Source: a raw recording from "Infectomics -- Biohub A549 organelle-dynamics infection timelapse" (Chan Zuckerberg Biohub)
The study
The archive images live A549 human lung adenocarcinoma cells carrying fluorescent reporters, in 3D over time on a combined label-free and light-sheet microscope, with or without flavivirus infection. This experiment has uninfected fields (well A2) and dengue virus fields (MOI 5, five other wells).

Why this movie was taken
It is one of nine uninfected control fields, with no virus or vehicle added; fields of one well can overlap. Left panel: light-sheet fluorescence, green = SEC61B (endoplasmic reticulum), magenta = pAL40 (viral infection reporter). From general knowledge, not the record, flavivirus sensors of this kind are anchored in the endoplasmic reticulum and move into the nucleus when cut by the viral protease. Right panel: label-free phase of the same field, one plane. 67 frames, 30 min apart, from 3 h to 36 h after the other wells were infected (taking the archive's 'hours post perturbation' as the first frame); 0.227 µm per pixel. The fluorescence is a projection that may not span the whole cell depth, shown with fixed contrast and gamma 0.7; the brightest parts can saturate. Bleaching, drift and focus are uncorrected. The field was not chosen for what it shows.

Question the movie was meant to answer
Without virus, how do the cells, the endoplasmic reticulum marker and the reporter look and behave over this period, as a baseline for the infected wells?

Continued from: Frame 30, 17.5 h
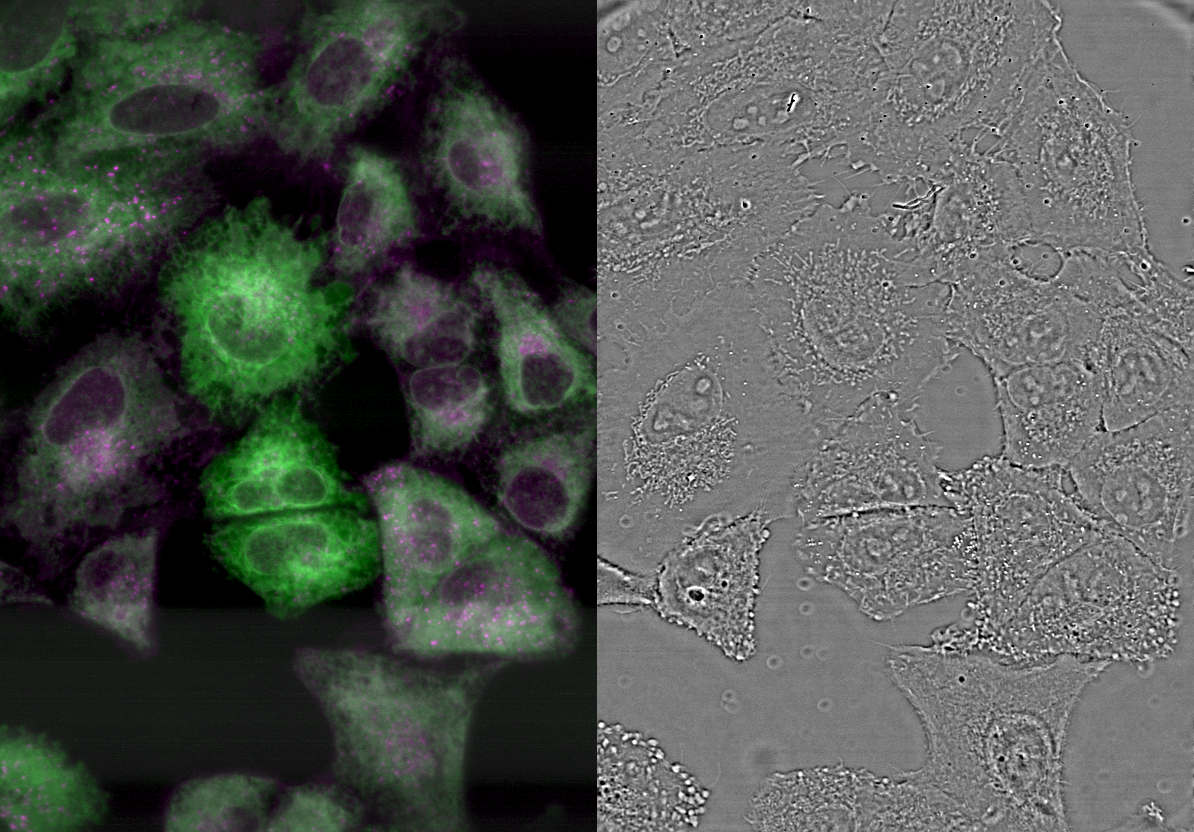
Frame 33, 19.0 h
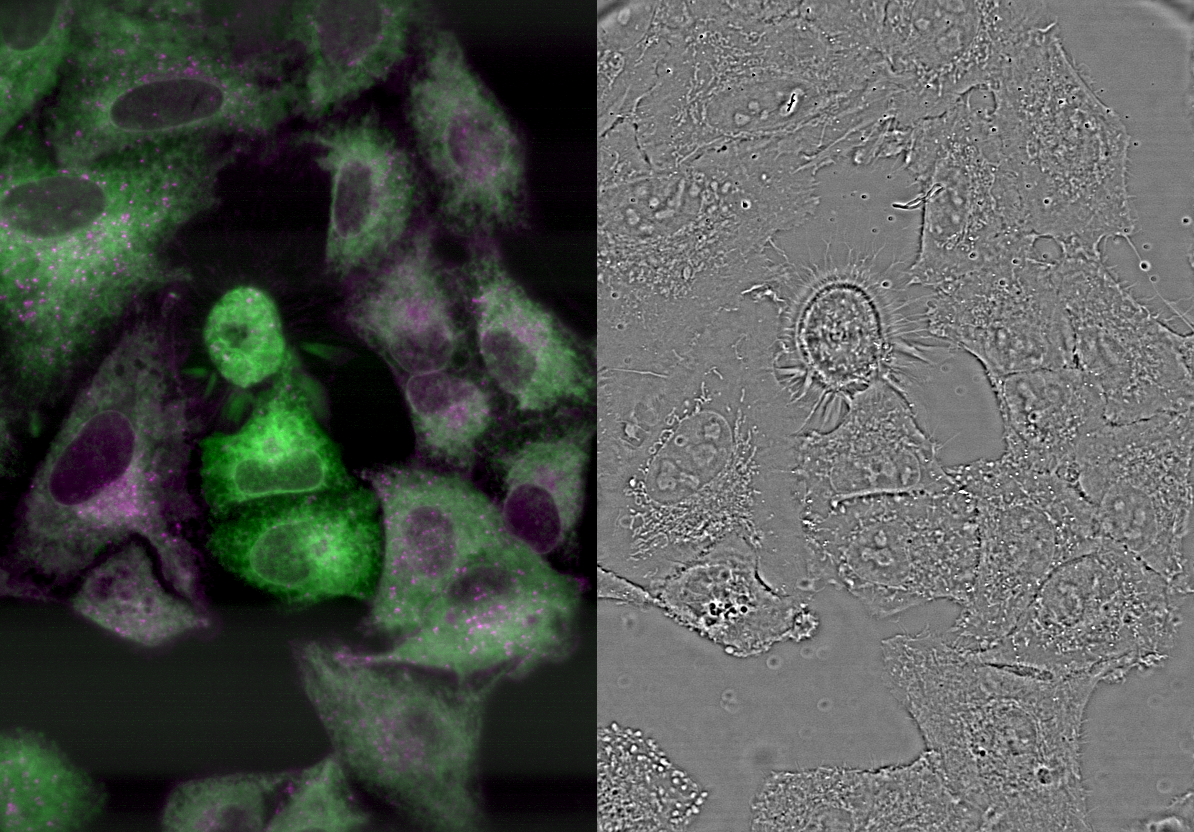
The upper cell of the original bright pair enters mitosis, about three hours after its presumed sister rounded. Its SEC61B nuclear outline blurs at 18.5 h while the cell is still flat, probably marking late prophase. By 19.0 h it is a ball with a central ER gap, where condensed chromosomes probably lie. Retraction fibres and leaf-shaped SEC61B-bearing remnants remain outside it, showing that ER is not always fully withdrawn during rounding.

In the newly divided pair below, the upper daughter's two nuclear compartments touch at 18.5 h and share one bar-shaped outline by 19.0 h. This favours a deep lobe or delayed nuclear merging over a separate missegregated nucleus.

The narrow upper-central cell respreads with its nuclear envelope intact, so its retraction was not mitotic. The cell left of the bright cells elongates, its nucleus smooths, and it crowds the vacuolated neighbour. Its weak nuclear pAL40 is clear within a sharp SEC61B outline, again supporting a real virus-independent nuclear pool.

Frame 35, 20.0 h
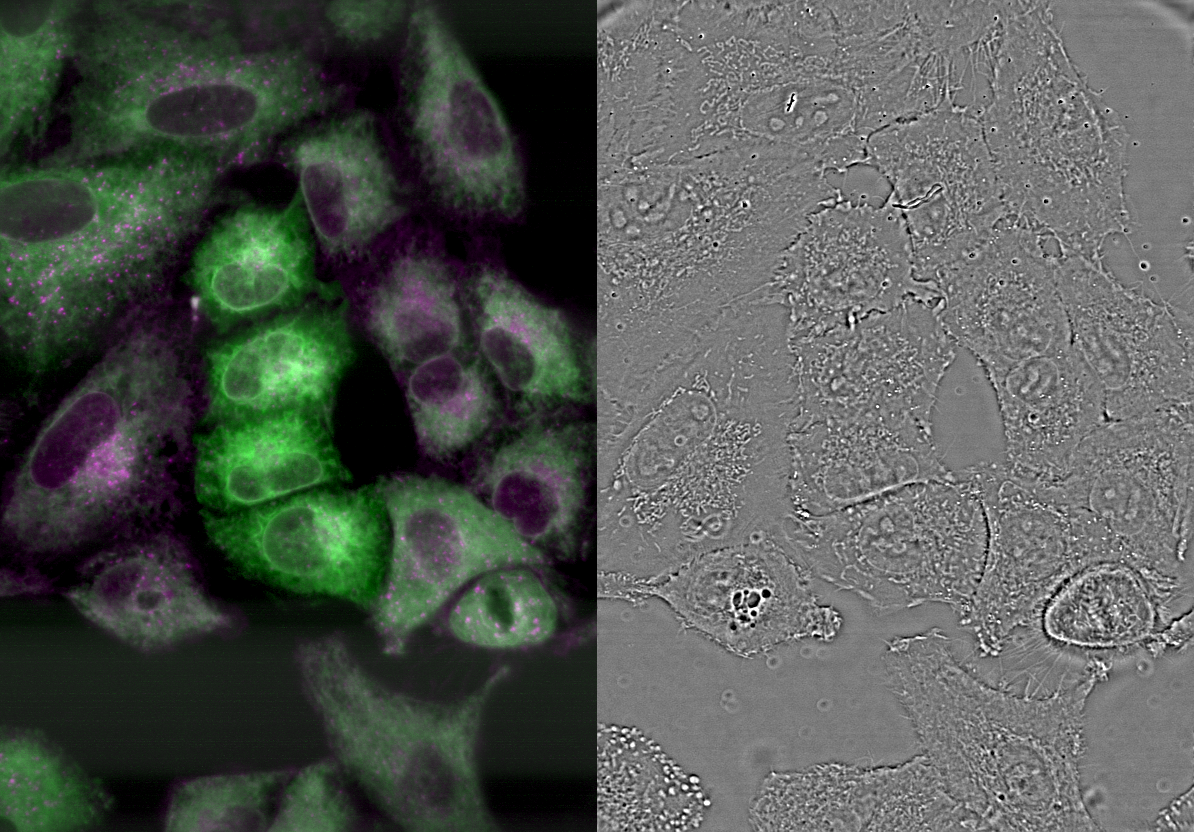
The original bright cell completes division quickly. By 19.5 h it is two daughters, and SEC61B already outlines a compact nucleus in the upper one as ER membrane rebuilds the envelope. The last ER-bearing remnant outside them is gone by 20.0 h, probably reabsorbed or covered as they respread.

By 20.0 h the upper daughter's enlarging nucleus is two-lobed with a bright seam. In the pair below, the upper cell's bar-shaped nucleus again shows two compartments, so a changing deep lobe now fits better than a completed merger, though two touching nuclei are not excluded. Both presumed sisters thus produced daughters with divided-looking nuclei. The cell left of the column was also two-lobed at 10.5 and 14.5 h, however, so this is not a trait of the bright lineage alone.

The lower-right cell goes from flat with an outlined nucleus at 19.5 h to a ball with a bar-shaped ER gap, probably a metaphase plate seen edge-on. Its pAL40 stays in puncta outside the gap. The vacuolated cell's vesicles appear as holes in SEC61B, so their lumens exclude ER.

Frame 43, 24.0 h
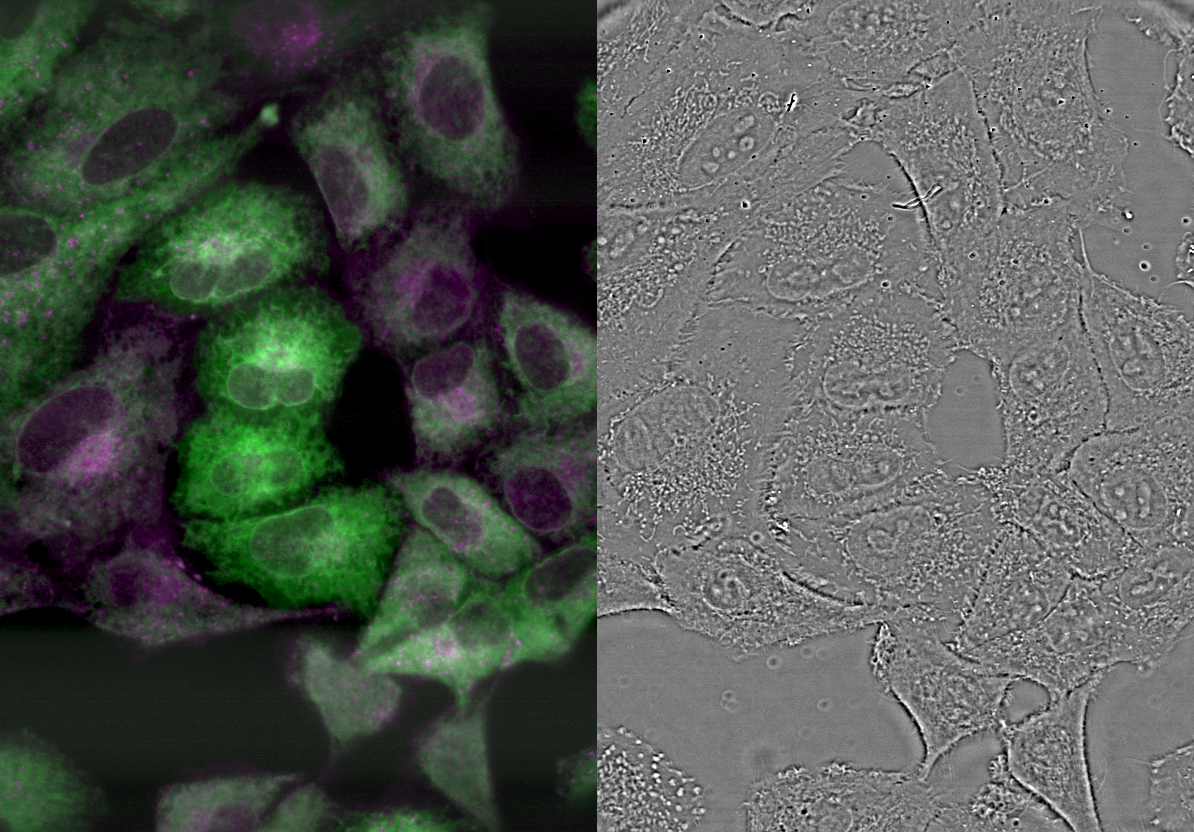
Three more uninfected cells divide in four hours, so rapid cycling persists as the patch becomes crowded. The lower-right metaphase cell is two by 20.5 h. Its triangular neighbour, flat at 21.5 h, is rounded with an ER gap at 22.0 h and two at 22.5 h. The cell below is in probable late anaphase at 23.5 h, with two parallel bars in phase likely to be separating chromosomes; half an hour later its daughters are spreading apart.

In the newest bright pair, the lower daughter's nucleus is notched at 20.5 h, bar-shaped at 21.5 h and two-lobed by 24.0 h. Such reversals favour dynamic lobing over separate nuclei. In both daughters dense ER sits beside the notch, perhaps near the centrosome.

The vacuolated cell loses its large vesicles by 24.0 h while stretching beneath the bright cells, so that vacuolation was reversible.

At the upper edge, where a pAL40-rich cell with very little SEC61B has stood since the start, a cell rounds at 22.5 h with retraction fibres and is flat again by 23.5 h; it is cut off by the field, so division cannot be confirmed. By 24.0 h pAL40 haze and puncta overlie a probable nucleus there. The missing SEC61B outline fits low SEC61B expression, and the signal is too weak and grainy to read as sensor cleavage.

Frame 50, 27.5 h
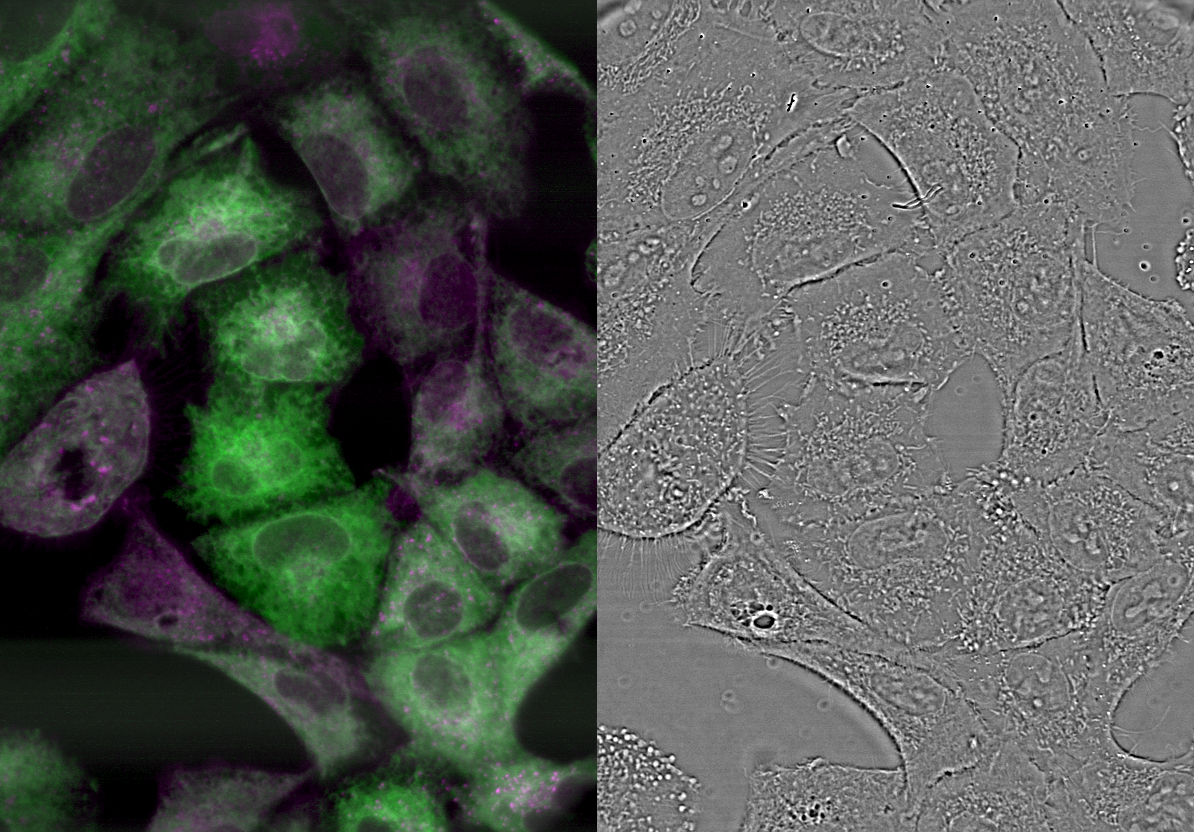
The large cell left of the bright column finally enters mitosis, after hours of nuclear indentation without dividing. It is flat with an outlined nucleus at 27.0 h. By 27.5 h its outline is lost, retraction fibres cross the vacated ground, and an irregular ER gap probably holds condensed chromosomes. Its pAL40 puncta, earlier clustered beside the nucleus, are scattered and stay largely outside the gap, where pAL40 is only about a sixth of that in the cytoplasm. Even nuclear envelope breakdown therefore produces no obvious pAL40 accumulation on chromosomes.

The vacuolated cell regains a large vesicle from 24.5 h, an ER-free hole in SEC61B by 27.5 h, so vacuolation is recurrent rather than simply resolved. One newborn daughter below crawls alongside it beneath the bright cells, lengthens, and shows an interphase nucleus.

In the bright column, the third cell shows one clear outline and one faint one at 25.0 h, then two outlines well apart at 26.5 and 27.0 h with dense ER between them. Two nuclei are now as plausible as a deep lobe, although a thin link outside the imaged depth could be missed. The lowest nucleus becomes a smooth oval.

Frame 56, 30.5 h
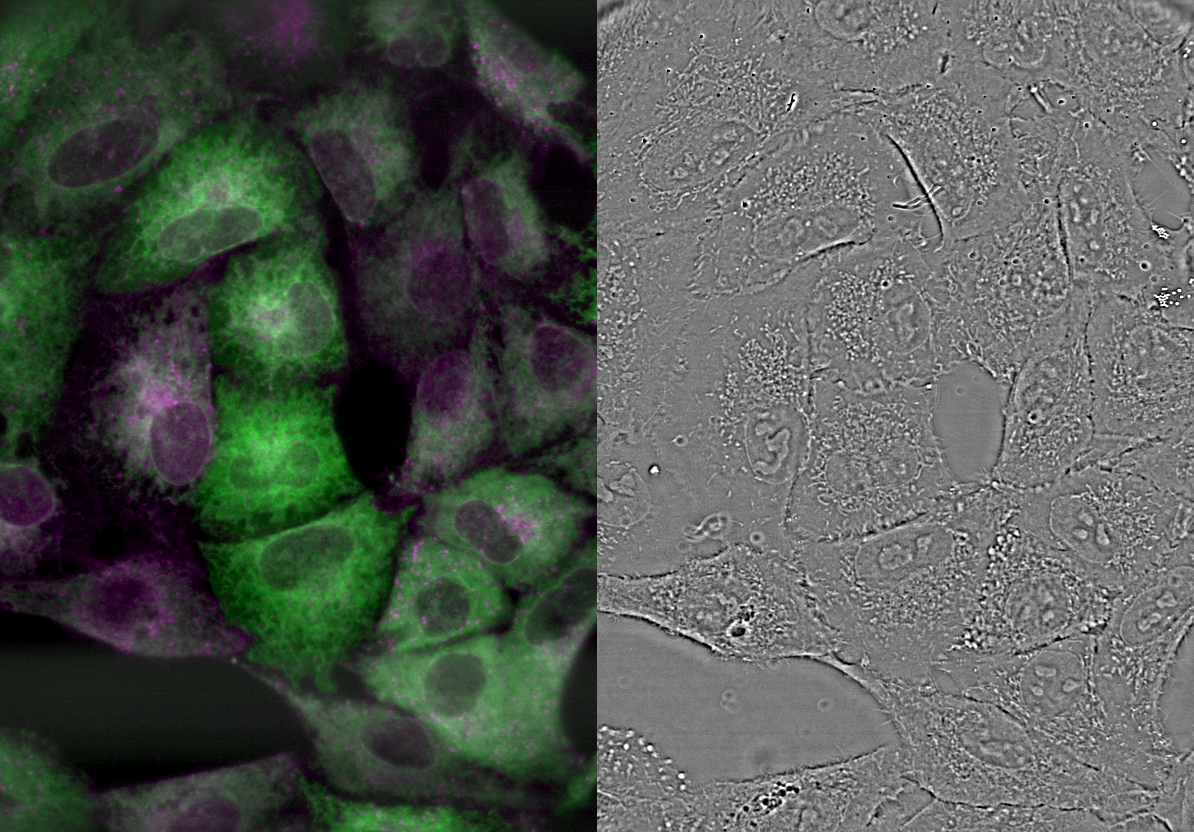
The large left-hand cell finishes mitosis within half an hour. By 28.0 h it is two daughters whose SEC61B envelopes are already closing around nuclei. pAL40, largely absent from the chromosome region at 27.5 h, returns as a smooth haze inside both nuclei by 29.0 h, and also traces their rims. This strengthens the case for a small diffusible pool imported after division without viral protease, beside sensor still held in the nuclear envelope. In the larger daughter, puncta gather beside the nucleus, probably around the centrosome. Its nucleus folds into two lobes at 29.5 to 30.0 h, with a sharp notch on the side away from the puncta as well as an indentation beside them, then becomes oval by 30.5 h as the cell presses against the bright column.

The upper-right cell also divides, rounded at 28.5 h and two by 29.0 h. Its daughters move apart and flatten.

In the bright column, the second nucleus shows two compartments at 29.0 h but one oval by 30.5 h, displaced to one side of the dense ER. The third stays divided-looking. The vacuolated cell's paired vesicles peak near 29.0 h, then shrink, perhaps by fusion with lysosomes or fluid export.

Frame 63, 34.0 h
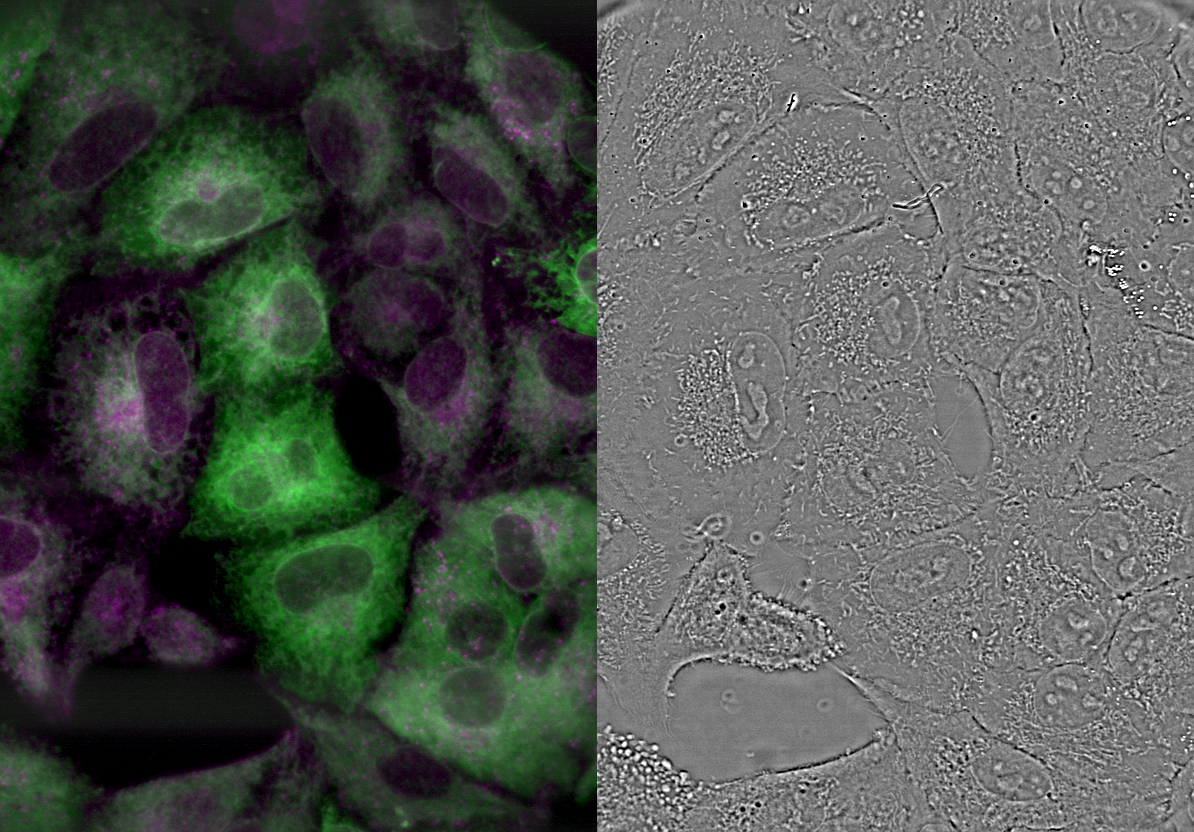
The recurrently vacuolated cell divides, so its swollen vesicles signalled neither infection nor lasting arrest. Its vesicles have gone by 32.0 h and it is still spread at 32.5 h. It has drawn in by 33.0 h with an irregular ER gap where chromosomes probably lie, and is two rounded cells at 33.5 h. By 34.0 h both daughters are respreading, with pAL40 in each. The pAL40-hazed cell right of the bright column also rounds, showing a chromosome-like bar in phase at 32.0 h, and is two by 32.5 h.

The larger left-hand daughter's nucleus elongates, is sharply notched at 33.5 h, and partly smooths by 34.0 h. The notch faces the bright column, on the side away from its puncta and dense ER, so pushing by organelles around the centrosome does not simply explain it; folding of a slack envelope or squeezing by the neighbour may contribute. The column's third cell differs: its two SEC61B-outlined compartments stay distinct, making true binucleation more plausible. Nuclear pAL40 remains a weak haze with a fine rim, without cleaved-sensor brightness.

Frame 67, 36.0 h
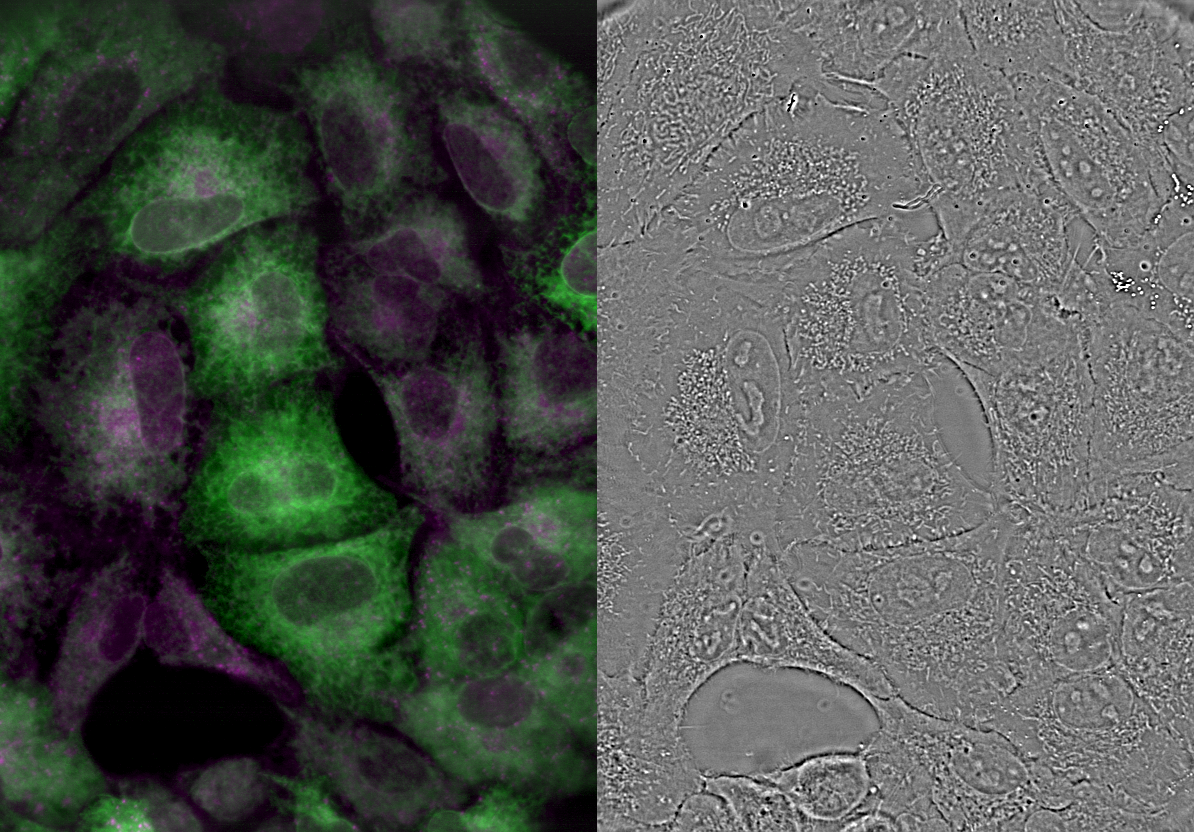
The daughters of the recurrently vacuolated cell complete their return to interphase while one more cell apparently divides. The daughters elongate and respread along the cell-free gap, closing most of the dark wedge beside the bright column. By 36.0 h their nuclei are again distinct and nuclear pAL40 is only weak. The gap becomes a smoother oval, probably through spreading with contractile tension at its rim. Beneath it, at the field's edge, a cell flat with a visible nucleus at 35.0 h has drawn in at 35.5 h, leaving retraction fibres and a dark gap in its ER. By 36.0 h two compact cells occupy its place, so it has most likely divided.

The large left-hand daughter's nucleus smooths, turns two-lobed at 35.0 h with the notch again away from its puncta, then smooths again by 36.0 h. A lower-right cell outside the bright column turns from oval to two-lobed by 35.5 h, so reversible lobing is widespread. The column's third cell keeps two compartments throughout, which fits binucleation.

The uninfected baseline thus includes division, vacuolation, nuclear lobing and weak nuclear pAL40, without strong nuclear accumulation.

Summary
Uninfected A549 cells kept growing, dividing and remodelling their ER, turning a sparse patch covering roughly 57% of the field at 3 h into a nearly confluent layer with small gaps by 36 h. About 19 divisions were visible, including two at the lower edge. Cells drew in, leaving retraction fibres, and SEC61B lost its nuclear outline around a gap where chromosomes probably lay. Within about an hour they were two cells, and SEC61B soon enclosed new nuclei as ER rebuilt the envelopes. The bright column arose from a presumed sister pair whose cells divided at about 16.5 and 19.5 h. In interphase, the ER spread as a network through flattening lamellae, often densest beside the nucleus. pAL40 was brightest in cytoplasmic puncta, passed to daughters, but also lay in a dimmer ER-like network and nuclear rim, and formed a weak nuclear haze that returned after division. Many margins lost their blebs as the cells flattened and gained neighbours. One cell repeatedly gained and lost vesicles between about 11.5 and 31.5 h, then divided at 33.5 h.

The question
The movie answers this partly. It shows a healthy, cycling baseline: SEC61B stays reticular with clear nuclear outlines in interphase, and pAL40 shows no strong nuclear accumulation (compare 3.0, 17.5 and 36.0 h). In nuclei profiled between 3.0 and 9.0 h, pAL40 was roughly half to two thirds of the adjacent perinuclear signal, while SEC61B was only a fifth to about a third, so part of the haze is probably a real nuclear pool. For contrast, in one dengue field of the same experiment most nuclei filled uniformly and far outshone an emptied cytoplasm by 14.5 h; none here did. Published ER-anchored sensors of this kind likewise co-localise with ER when uncut and enter the nucleus on dengue infection (PMC9640912). Blebbing (3.0 h), vacuoles (17.5, 27.5 h), mitotic ER gaps (27.5 h), lobed nuclei and weak nuclear pAL40 (10.5, 36.0 h) all occur without virus, so none alone indicates infection. SEC61B varies too widely between cells for brightness to report ER stress. One field cannot give well-wide frequencies, and bleaching and projection prevent a firm intensity threshold for nuclear pAL40.

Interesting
Bright pAL40 puncta fade: their signal above a fixed threshold, per cell area, fell about fourfold by 14.5 h and more than tenfold by 36 h, while diffuse pAL40 lost about 40% and SEC61B about half. Two other fields of this well lost puncta similarly, and so did the dengue field, so this is not particular to this field. Bleaching, dilution by division, degradation or a shrinking lysosomal store could all contribute, and a fixed threshold exaggerates the loss. I am confident of the trend, not its cause. Lysosomal dye, unexposed controls and a fluorophore-only construct would test it; blotting nuclear fractions would show whether the haze is intact sensor or a fragment.

The bright column's third cell looks divided-nucleate from about 17 h to 36 h, though bar-shaped around 19 to 20.5 h, while other nuclei fold and smooth again. Some notches face dense ER and puncta (10.5 h), others lie on the opposite side (33.5, 35.0 h), so centrosome-linked forces cannot be the whole explanation. I am fairly sure of the folding, less of binucleation. DNA, lamin and centrosome markers in full 3D, plus microtubule disruption, would separate these.

Recurrent vacuolation before a completed division suggests reversible macropinosome or endosome swelling. I am confident it reversed, unsure of origin. Dextran uptake and Rab5/LAMP1 markers would test this.

